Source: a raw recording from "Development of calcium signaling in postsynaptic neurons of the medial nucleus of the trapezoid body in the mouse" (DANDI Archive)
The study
The medial nucleus of the trapezoid body (MNTB) is an auditory brainstem relay of glycinergic neurons, each driven by a giant glutamatergic synapse, the calyx of Held. The authors imaged calcium in MNTB neurons in brainstem slices from mice aged one day to three weeks, spanning hearing onset at about day 12, while giving transmitter receptor agonists or trains of electrical stimuli.

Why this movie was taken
It is one recording of many, collected to compare receptor-driven calcium signals across ages; it was not chosen for what it shows. Here NMDA (agonist of NMDA-type glutamate receptors) is applied to a slice from a female mouse at postnatal day 14. Times and doses are not stored. Widefield fluorescence of GCaMP, brighter as calcium rises. Left: fluorescence, fixed contrast, not corrected for bleaching. Right: dF/F against each pixel's first 40 s, smoothed, roughly corrected for bleaching; black is -8.3%, dark grey no change, white +25%. Motion is uncorrected: paired light and dark edges suggest tissue movement, slowly darkening cells may be bleaching, bands or uniform shifts may be optical. 100 frames, about 6 s apart (every second raw frame, pixels binned 4x4), 0 to 595.1 s. Scale not recorded; the view may be rotated or mirrored.

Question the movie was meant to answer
Does calcium in MNTB neurons change during an NMDA recording at this age, and if so when, in which cells and for how long?

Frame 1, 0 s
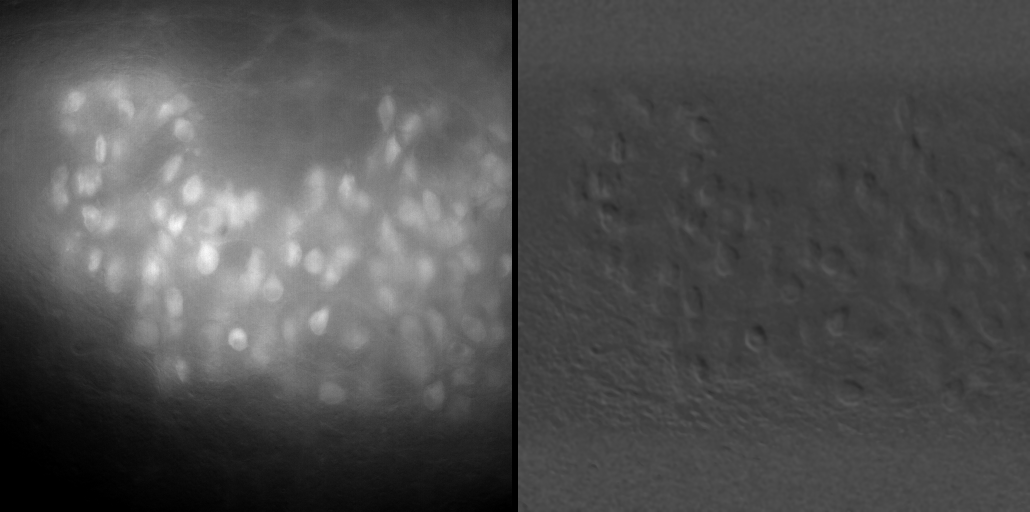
The MNTB's principal neurons sit here in a slice at rest, two days after the usual onset of hearing. Dozens of compact, round to oval GCaMP-filled somata are packed into a broad band, with much dimmer tissue outside it; their shape and grouping fit MNTB principal cells. In the intact brainstem, each is driven by one calyx of Held from a globular bushy cell of the opposite cochlear nucleus, and converts that excitation into precisely timed glycinergic inhibition. The calyces are not visible.

Fast AMPA receptors carry most transmission at mature calyces. NMDA receptors admit calcium but are blocked by magnesium near rest, and reports differ on their fate around hearing onset: one line of work describes a decrease, another finds their currents maintained but faster, with GluN2C becoming dominant (both cited in PMC5541344; the second also in PMC4929335). Bath NMDA therefore asks how much of that calcium route survives at P14, along with any calcium channels opened by the depolarization.

No soma stands above its own baseline yet: dF/F is near zero, and the paired light and dark rims around cells reflect slight tissue movement rather than calcium entry. The brighter somata probably differ in GCaMP expression, depth or resting calcium, which raw fluorescence cannot separate. One ring-shaped cell with a dim centre probably keeps GCaMP out of its nucleus, as healthy cells often do.

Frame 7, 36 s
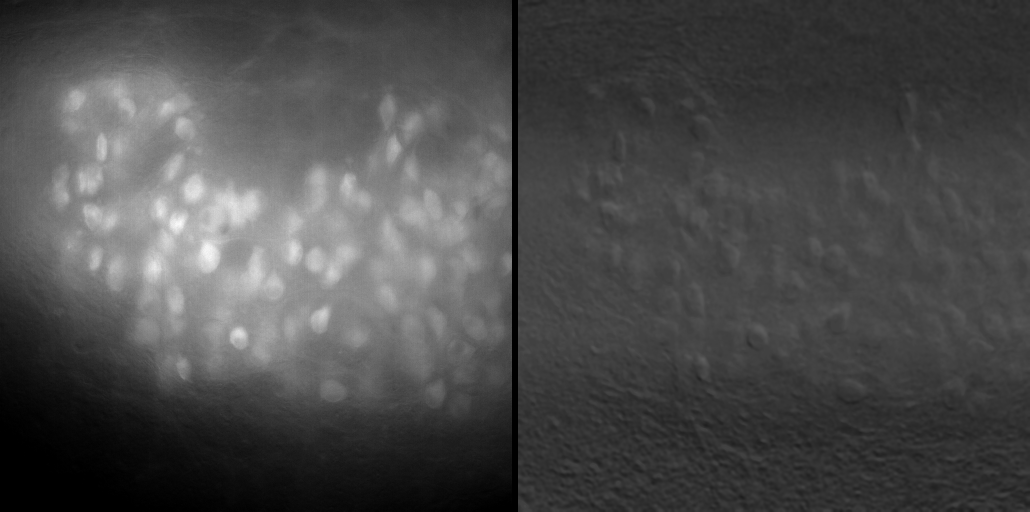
The MNTB neurons stay at rest, with no soma separating clearly from its neighbours or from the tissue between them. The cell pattern in raw fluorescence is unchanged, and the ring-shaped cell keeps its dim centre. The somatic band looks slightly lighter in dF/F by 36 s, but its difference from the darker strips above and below reverses between frames and spans cells and cell-free tissue alike, so it is probably optical. Light and dark cell rims fade by 18 s and then return with sides largely swapped, as expected if the slice drifts slowly through its average baseline position.

This quiet is plausible for a slice: the cochlea, which drives bursts in this pathway before hearing onset, is gone, and calyces probably fire little without stimulation. Isolated spikes could still pass unseen at this sampling. Because these frames help define the baseline, they cannot tell whether NMDA has arrived, only that no clear response has begun.

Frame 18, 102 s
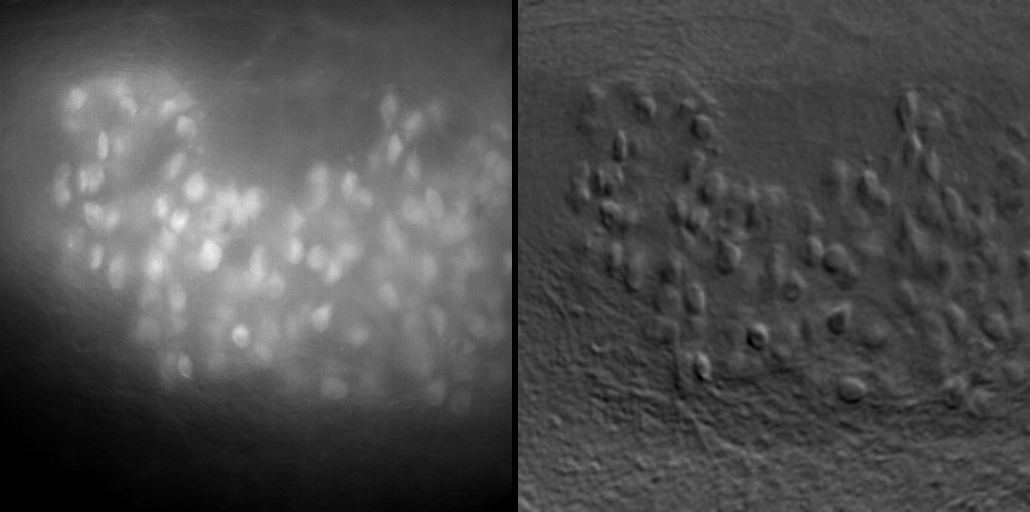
The MNTB neurons still show no clear calcium response, and what changes over this minute is mostly the slice's position. The light and dark sides of somata strengthen gradually from 48 to 102 s with similar orientation across the nucleus, as steady tissue drift would produce; calcium entry should instead lighten whole cell bodies. A thin process beyond the lower edge of the somatic band emerges at the same gradual pace, so it too is probably a displaced fibre or vessel rather than an active axon.

A few somata along that edge look lighter inside, while others, including the ring-shaped cell, darken on one side. Its dim centre is also harder to see in raw fluorescence, so a small focus change may contribute. Between 72 and 78 s the tissue outside the band lightens abruptly relative to the cells, probably optically.

Either NMDA has not reached these neurons, or any calcium rise is too small to separate from the drift.

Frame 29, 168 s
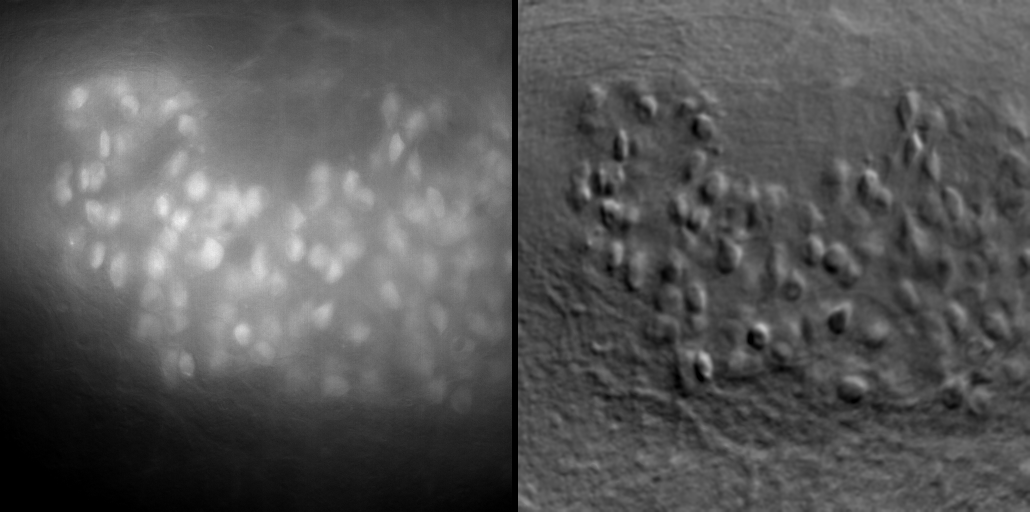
A calcium response probably begins at the end of this interval, outside the MNTB first and then faintly within it. To 156 s the somata only gain stronger light and dark sides in an unchanged orientation, as slow tissue drift would produce, and the nucleus as a whole follows its earlier gentle fading.

Between 156 and 168 s the tissue beyond the upper edge of the somatic band lightens by about 3.5% beyond the flicker shared with the tissue below, most toward the end of the nucleus that runs out of the field. The somata begin to rise too, by a little under 2% above their own trend. That is small, but nearly all share it and drift could not brighten them together.

NMDA may be reaching the slice now, acting first on neuropil or out-of-focus cells outside the nucleus, where access or receptor number could be greater. Because GCaMP tracks calcium rather than the drug, the delay before the principal neurons could also reflect magnesium block, which must be relieved by depolarization before much calcium enters. A change in bath flow or optics remains possible until the rise proves to last.

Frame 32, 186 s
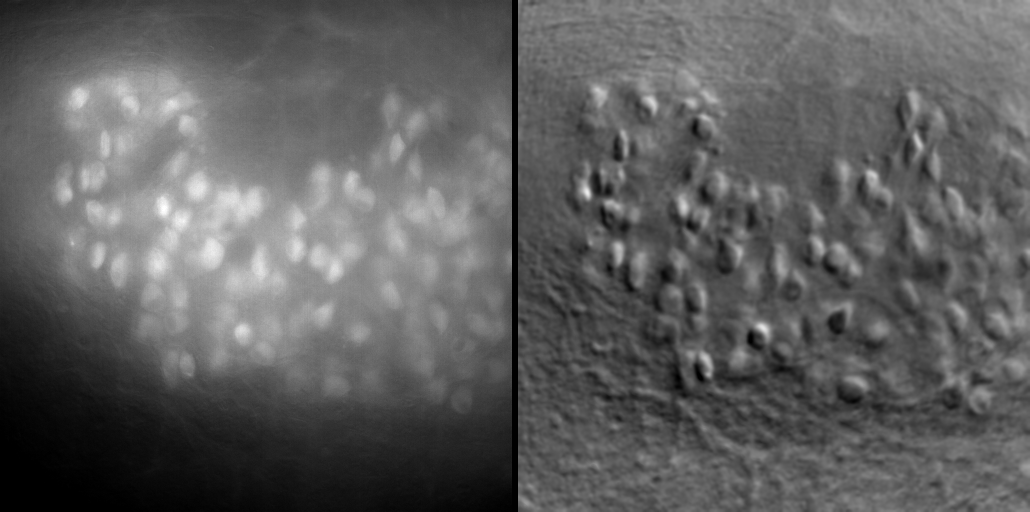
Calcium is now rising in MNTB neurons across the nucleus. Between 168 and 186 s most somata brighten at both ends and in the centre, and typically by more than the tissue around them, which neither drift nor a uniform change of light would do. The rise averages about 4 to 5% above the cells' earlier trend. The ring-shaped cell joins abruptly, its centre brightening by roughly 8% between 168 and 174 s. Many cells keep dark sides in dF/F, but those mark where a displaced soma used to lie, not a neuron that fails to respond.

Once NMDA opens its receptors, calcium can enter through them directly, and the depolarization can relieve magnesium block and open voltage-gated calcium channels, so a slow start should feed on itself. The recording cannot separate these routes, nor direct action on each cell from extra excitation by its neighbours.

The tissue beyond the upper edge peaks near 174 s and is already slipping back, while the somata still climb. It may hold a different cell type or processes whose calcium is cleared sooner.

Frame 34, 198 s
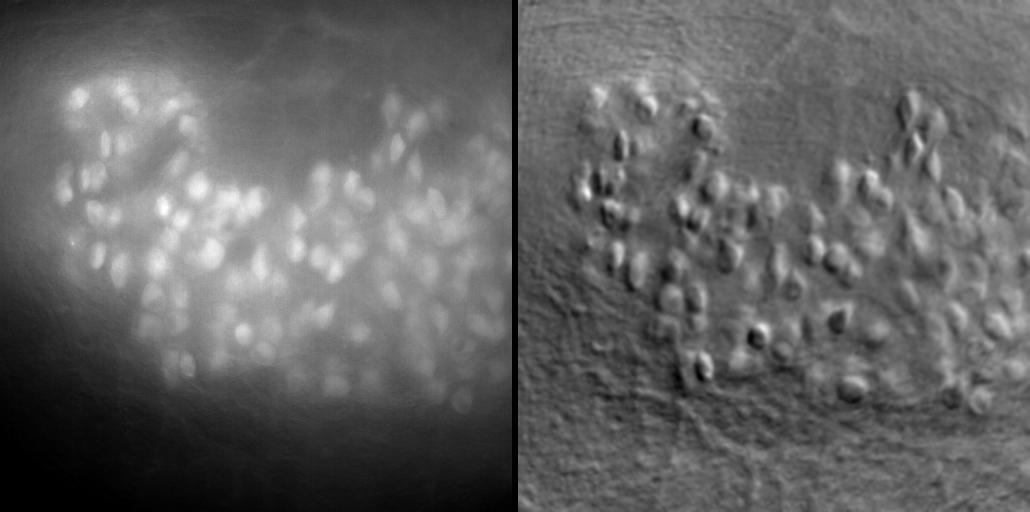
The calcium rise in MNTB neurons accelerates and is clearly shared, with the end of the nucleus that runs out of the field leading. From 192 to 198 s the somata climb from about 5 to 8% above their earlier trend. Averaged over cells and the tissue between them, dF/F reaches about 7% at the leading end, 5% in the centre and 4% at the opposite, curled end. The paired light and dark rims hardly change over this step, so extra drift does not explain it.

The tissue between somata rises with them. Dendrites and out-of-focus neurons probably both contribute, because widefield light from deep cells spreads over the gaps.

A gradual build-up over tens of seconds, sweeping from one end, fits NMDA soaking into the slice and admitting calcium faster than neurons can pump it out or store it in mitochondria. A difference in receptor number or depth along the nucleus could give the same order, so the sweep need not trace the drug front alone.

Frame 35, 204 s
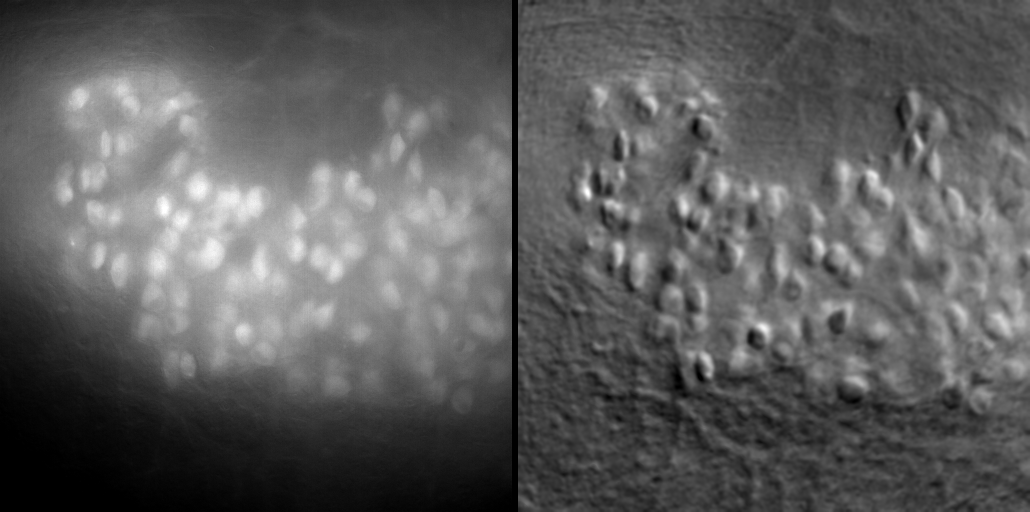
Calcium keeps climbing in the MNTB, though this 6 s step is modest. Averaged over the nucleus, dF/F rises to just over 6%, reaching about 8% at the leading end, nearly 7% in the centre and 5% at the curled end. Much of the gain here is in the tissue between somata, probably calcium in dendrites and light from deeper neurons.

The abrupt darkening above and below the nucleus is not calcium clearance. Both strips drop by about the same fraction at once, although their brightness and content differ, while rows through the middle do not, so it probably comes from uneven exposure across the image.

It also does not cancel the lightening outside the upper edge. Judged against the strip below, that tissue is still above baseline: it is fading toward the leading end, but holding or rising near the curled end, where the response is arriving later. The earlier suggestion that calcium rose outside the nucleus first therefore still stands.

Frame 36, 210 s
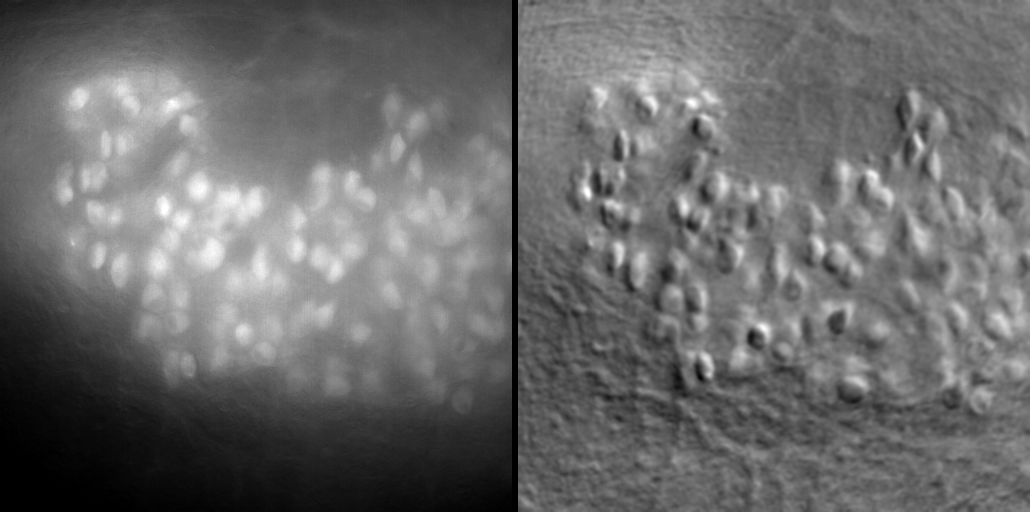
The calcium rise now catches on at the curled end of the MNTB. Between 204 and 210 s this end climbs from about 5 to 7% dF/F, the centre from under 7 to 8% and the leading end from about 8 to 9%, so the nucleus as a whole gains more than in the previous step. Lightening is conspicuous around the curled end's upper corner, in somata and surrounding tissue together, as expected where GCaMP-filled dendrites and blurred cells overlap.

Tissue above and below the nucleus recovers its brightness at the same moment. That part is the flicker of the outer rows and says nothing about calcium, but rows through the middle of the nucleus do not share it, and there the climb is smooth.

The laggard end catching up argues that nearly the whole nucleus responds to NMDA at this age, with timing set by drug arrival, depth or receptor supply. Entry still clearly exceeds extrusion and mitochondrial uptake.

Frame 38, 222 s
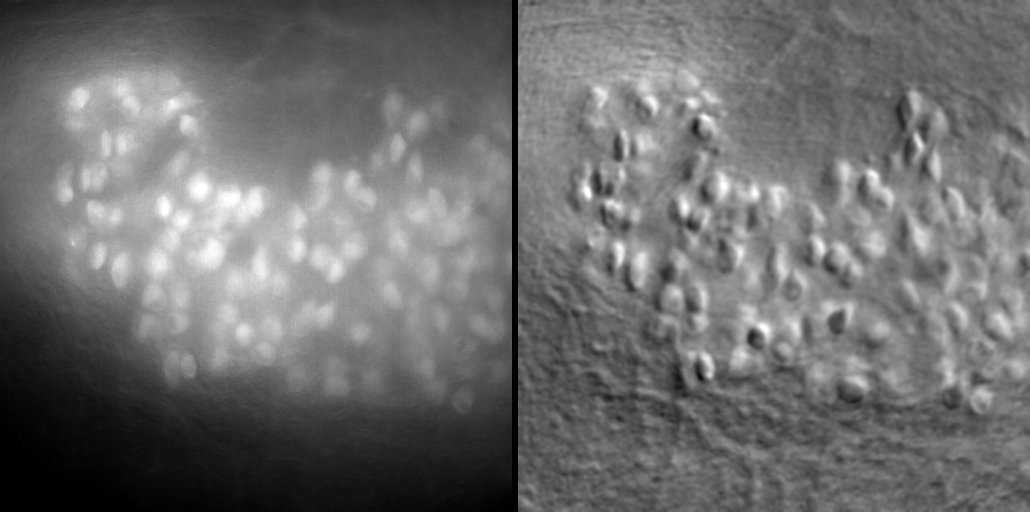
Calcium in the MNTB continues to rise, and the difference between its ends is nearly gone. By 222 s the nucleus averages between 9 and 10% dF/F, with the curled end at about 9% and both the centre and the formerly leading end near 10%. The tracked somata are typically about 12% above their earlier fading trend, and many stand out more in raw fluorescence as well, so the rise does not depend on the bleaching correction.

Tissue between somata lightens in step, whereas tissue below the nucleus rises far less. That confinement fits calcium in GCaMP-filled dendrites and somata, with their scattered light filling the gaps.

A rise this slow, still building about a minute after onset, is much longer than a single spike would produce. It fits continued entry through open NMDA receptors, probably aided by voltage-gated calcium channels, outrunning pumps and mitochondrial uptake.

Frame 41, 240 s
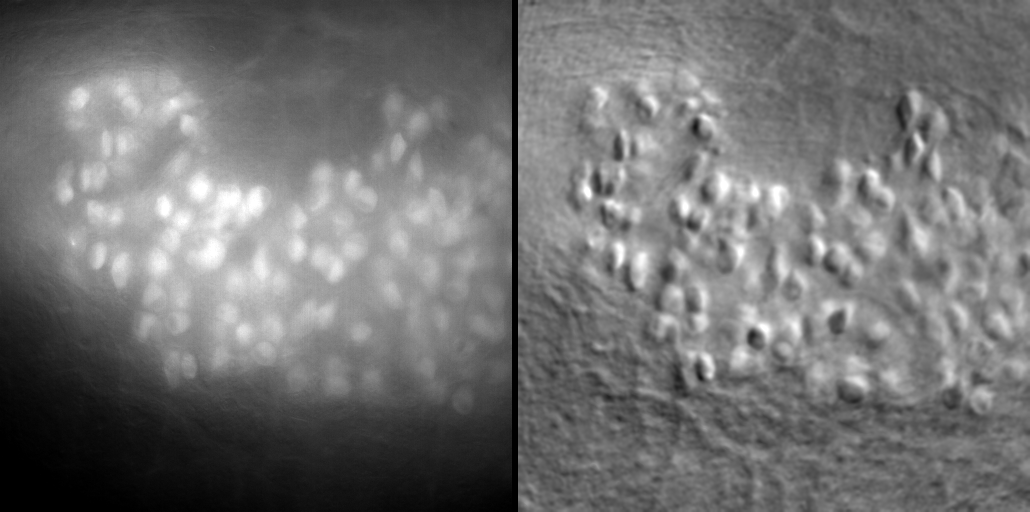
The MNTB's calcium response reaches its height. By 234 to 240 s the nucleus averages about 10.5% dF/F, and raw fluorescence is almost as far above its starting level. The centre is highest at over 11%, the curled end has caught up at about 10%, and the end that led has been level since 228 s. Every soma that could be followed is brighter than it was before onset, most by 6 to 15% in raw fluorescence. A few outliers may owe part of that to the slow focus change.

This is a shared, nucleus-wide response rather than a few scattered cells. The slowing climb suggests that calcium entry and clearance are coming into balance, as receptors desensitize, drug concentration levels off, or pumps and mitochondria work harder as calcium rises.

The rise took roughly 80 s. That pace fits bath drug soaking into tissue better than synaptic events, which would be over in milliseconds to seconds. NMDA-driven calcium entry therefore probably persists in these neurons two days after hearing onset.

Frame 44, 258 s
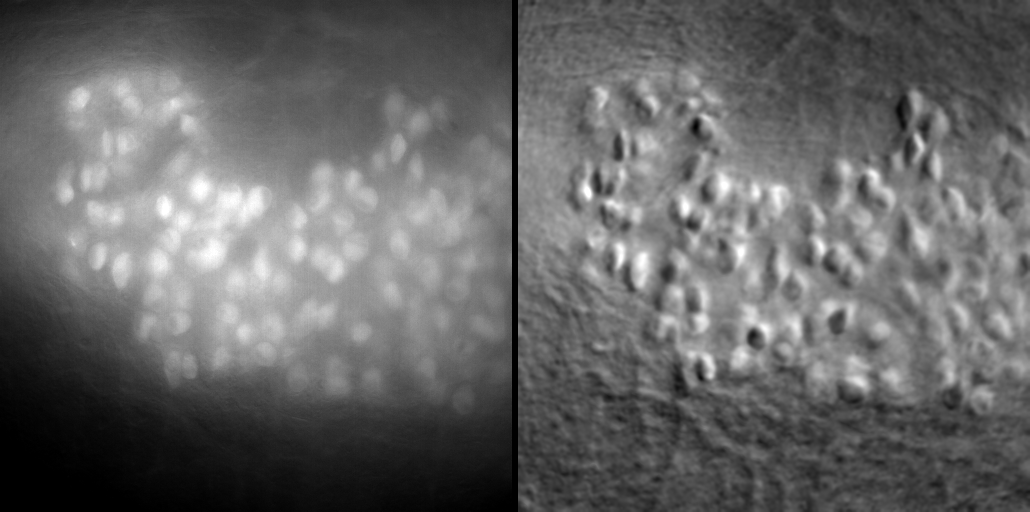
Calcium in the MNTB has passed its peak and is starting to fall. Between 240 and 258 s the nucleus slips from about 10.5 to 9.3% dF/F, and raw fluorescence falls by a similar or slightly larger amount. The decline begins at about 246 s across the nucleus, so no single group of cells accounts for it. Somata still stand well above their pre-response level.

Entry is probably weakening while extrusion and mitochondrial uptake continue, either because NMDA receptors desensitize, partly through their own calcium load, or because the drug is leaving. Bleaching adds a little to the raw fall but was far slower before the response, so it does not explain the turn.

The tissue above and below the nucleus darkens sharply at 258 s, again together and by the same fraction; that is flicker of the outer rows, not clearance. Individual somata also lose some contrast as the tissue keeps creeping through focus, so the broad average is a better guide to calcium than any one cell body.

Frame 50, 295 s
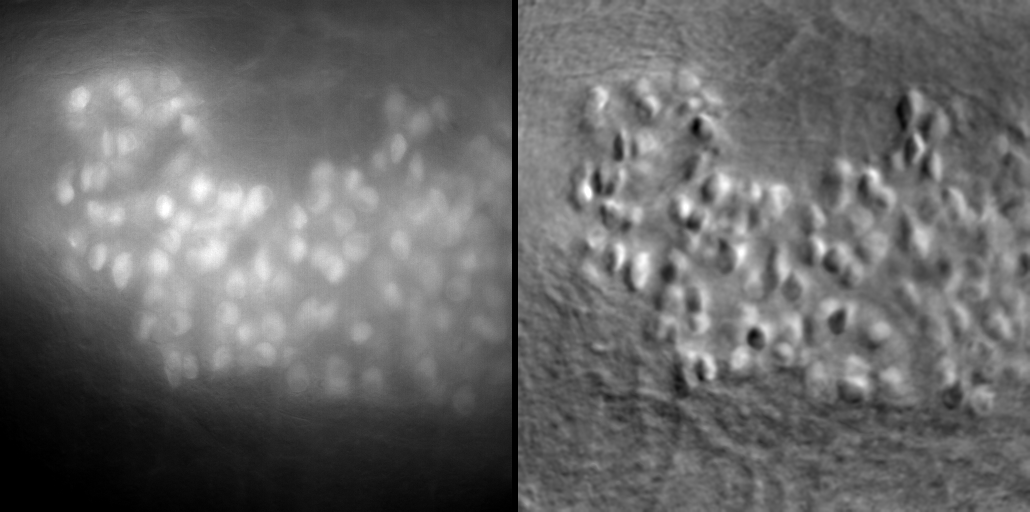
The MNTB neurons are recovering slowly. By 295 s the nucleus has fallen to about 8% dF/F from just over 9% at 258 s, and raw fluorescence remains about 6.5% above its starting level, so most of the response is still there about a minute after the peak. The end that led is now slightly lower than the centre and the curled end, as if the first cells to respond were also the first to recover, although the difference is only about one percentage point and that end is also drifting fastest out of its original focus.

The darkening of tissue between somata is part of this fall. It follows the cell bodies because much of its light is scattered from them and their dendrites. The quick swings below the nucleus are separate flicker in the outer rows.

Recovery this gradual suggests that entry has weakened rather than stopped: neurons usually clear a calcium load within seconds once entry ends, so some NMDA receptors are probably still open.

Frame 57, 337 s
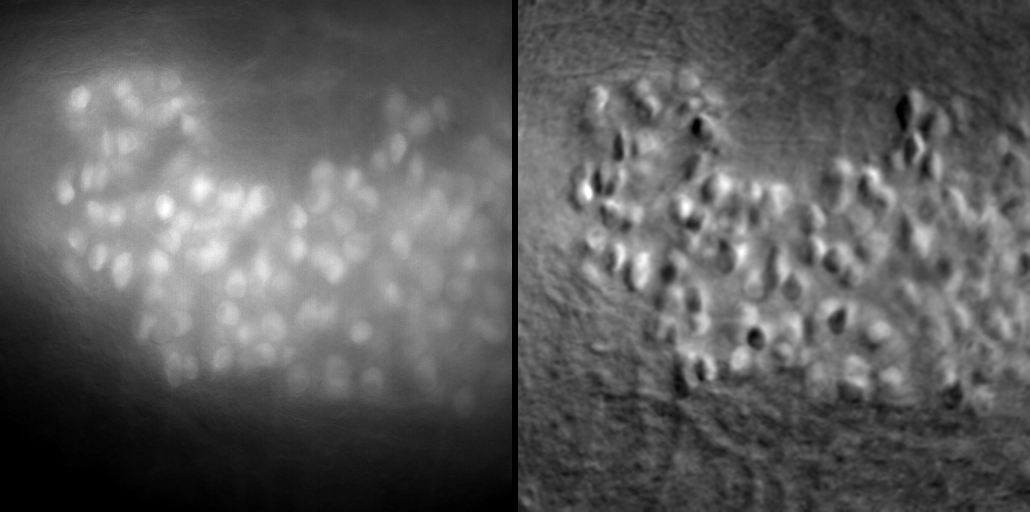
Calcium in the MNTB keeps falling slowly. At 337 s the nucleus stands at about 7% dF/F, roughly two thirds of its peak, and the decline since 295 s continues in the same direction at both ends and in the centre. The dip at 295 s was therefore part of a real recovery. The light and dark sides of cells persist because they mark how far the tissue has shifted, and they should not be read as cells that have or have not responded.

One interpretation is that NMDA is still present, with desensitization slowly trimming the entry; another is that the drug is already washing out of the slice, which would also take minutes. The application time, which the file does not hold, would decide.

Tissue above and below the nucleus drops sharply at 337 s while its middle rows do not, the same outer-row flicker as before. It carries no information about calcium.

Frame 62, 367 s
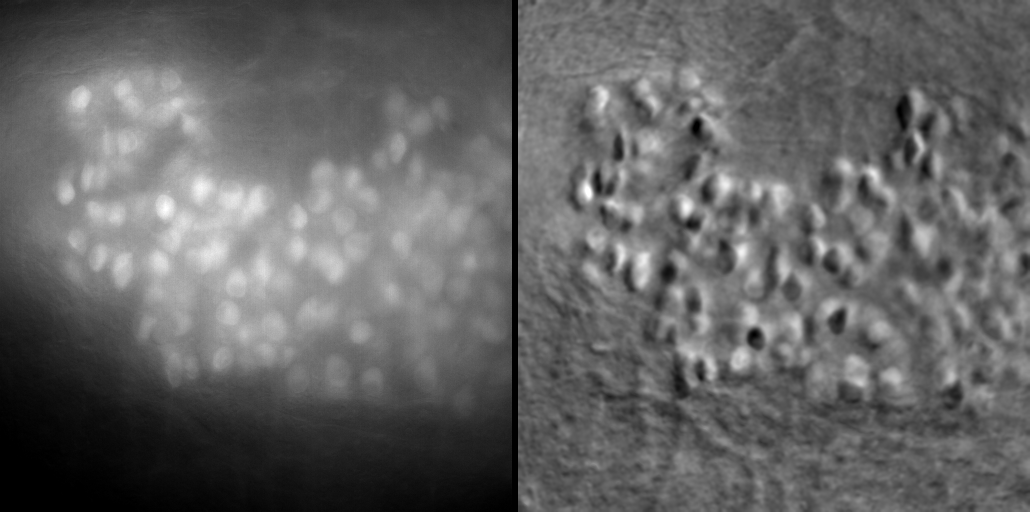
The MNTB neurons continue their slow recovery. Across these 30 s the nucleus loses about half a percentage point of dF/F, to between 6 and 7%, and the loss is shared by the centre and both ends. Raw fluorescence falls by about one point, part of it bleaching. The darkening of the soft-edged soma deeper in the band goes with this general fall, although slow defocus also dims and blurs it.

Clearance by plasma membrane pumps, exchangers and mitochondria is thus ahead of entry, but only just. A residual current through NMDA receptors, or a raised resting depolarization that keeps some voltage-gated channels open, could hold calcium up for this long. Slow washout from deeper tissue would look the same.

Flicker outside the nucleus at 343 to 361 s is faster than this trend and confined to the outer rows, so it does not set its size.

